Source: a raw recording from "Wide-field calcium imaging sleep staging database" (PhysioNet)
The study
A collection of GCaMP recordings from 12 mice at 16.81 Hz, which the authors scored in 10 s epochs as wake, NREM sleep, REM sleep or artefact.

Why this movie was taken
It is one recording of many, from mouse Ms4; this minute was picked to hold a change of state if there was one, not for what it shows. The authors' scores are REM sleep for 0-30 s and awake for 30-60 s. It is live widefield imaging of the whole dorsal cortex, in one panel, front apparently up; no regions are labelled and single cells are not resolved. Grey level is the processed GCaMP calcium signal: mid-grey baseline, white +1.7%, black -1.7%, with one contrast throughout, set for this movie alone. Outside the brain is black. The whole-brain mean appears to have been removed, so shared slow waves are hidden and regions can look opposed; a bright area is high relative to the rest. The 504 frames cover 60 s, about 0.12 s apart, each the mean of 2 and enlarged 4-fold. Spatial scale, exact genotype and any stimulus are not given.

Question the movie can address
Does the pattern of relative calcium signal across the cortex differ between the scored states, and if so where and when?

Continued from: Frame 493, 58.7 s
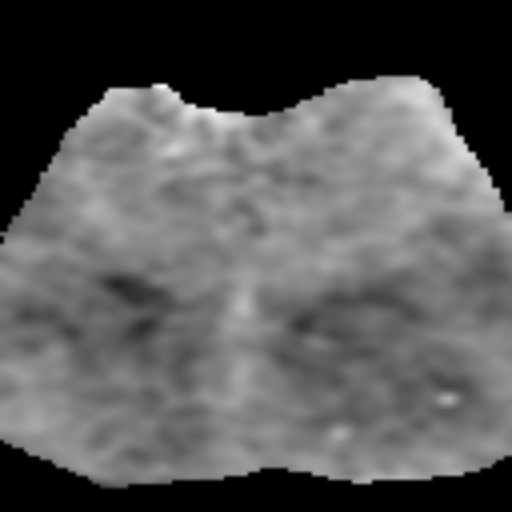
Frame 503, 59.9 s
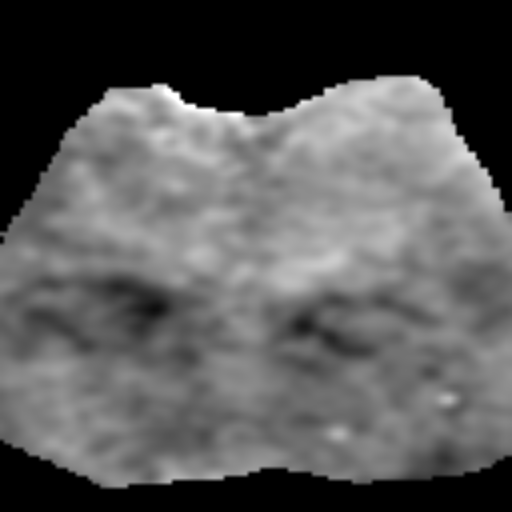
The awake-scored cortex reaches its strongest reversed contrast of the minute, with parietal and medial posterior areas below the front, and ends with part of it remaining. Low patches deepen on both sides from 58.7 to 59.3 s, when the front leads the back by about 1%, as cortex just ahead of them, perhaps limb motor and somatosensory, rises in both hemispheres. The patches weaken at 59.6 s and partly deepen again by 59.9 s. A fall over about 0.6 s, while the rear margin is fairly steady, fits GCaMP-expressing neurons losing shared thalamic drive while motor areas stay engaged, although mean removal could exaggerate the opposition.

The posterior midline fades as the patches deepen, so sinus displacement now explains them less well than I suggested at 58.7 s. Their curved outlines stay in place, however, so vessels probably shape them, and the quick relapse suggests that some pulsation or movement remains.

The front therefore goes from below the back in REM to often above it late in waking. The largest drop in that contrast came at about 31-34 s, close to the scored boundary. The rest of the switch was slower and uneven, crossing balance near 41 s, and one transition cannot establish a rule.

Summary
Cortical neurons admit calcium when they spike, and GCaMP reports the pooled result. Thalamic input, callosal connections and neuromodulators coordinate these regions, so paired changes in both hemispheres suggest shared drive. In scored REM sleep, frontal and presumed motor cortex sat below the brain-wide mean by 2.5 s while a middle-to-posterior band stayed relatively active, a difference of about 0.8%. It halved at 14-16 s while the brain margins were steady, returned by 18.8 s, and reached its greatest size, about 1.5%, at 30.0-30.7 s. The midline rose from about 29.5 s and the rear margin began rapid swings at about 30.6 s, probably because the mouse moved as atonia ended. The contrast then collapsed to about 0.4% by 33.6 s, the posterior band falling before the front rose. A posterior band returned for about a second at 35.3 s. Front and back were balanced near 41 s, and from 44 s parietal and medial posterior cortex repeatedly fell below the front, most clearly at 48-52 s and 58.7-59.9 s. Brief paired rises of lateral and frontal cortex (37.8, 44.4 s) peaked together with margin swings, so displacement explains them at least as well as limb or whisker feedback. Blood volume probably contributes too.

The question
The movie answers partly. Relative calcium signal favours middle-to-posterior cortex throughout scored REM and is balanced or favours the front in most of scored waking after about 41 s. Parietal and medial posterior cortex shows the difference best, with frontal cortex changing oppositely. The main step, at about 31-34 s, is close to the scored boundary; the remainder is slow and uneven. This agrees with other mouse work, in which retrosplenial and visual cortex lead in REM and motor cortex is suppressed in REM and most active in waking (PMC9653484). The pattern is not exclusive to REM: it softened at 14-16 s, recurred in waking at 35.3 s, and a similar parietal-lateral band appears in another recording of this mouse during scored waking with steady margins. Mean removal hides which end changes. If each point is also measured against its own baseline, as the mid-grey level implies, a front above the back in waking means only a shift from that baseline. One transition in one mouse cannot establish a rule.

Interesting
1. Parietal cortex carries the same fine curved streaks with opposite sign in REM and late waking. They are positive again at 35.3 s and in the steady waking recording of the same mouse. A fixed structure, probably vessels, therefore seems to scale with the regional signal, and movement is not needed to flip it. I am fairly confident of this, but less sure whether blood absorption creates part of the regional change. Simultaneous reflectance imaging, or calcium-insensitive fluorescence, would separate the sources.

2. The posterior band returned on both sides within about half a second, peaked at 35.3 s and subsided within about a second. This could be sensory feedback, or REM-like drive returning after the scored boundary. My confidence is low because the brain was probably moving. EEG, EMG and whisker video across many awakenings would distinguish these.

3. A compact posterolateral spot, probably not neuronal, is stationary throughout REM and then moves toward the midline by about 1.4% of the imaged width between about 32 and 46 s, and stays there. Waking may change posture or intracranial pressure and leave the brain resting differently. The shift runs alongside the loss of the posterior lead, so displacement could exaggerate it, but the halving at 14-16 s occurred with almost no such shift. I am fairly confident of the displacement, less of its cause. Tracking vessels in raw images alongside EMG would test it.

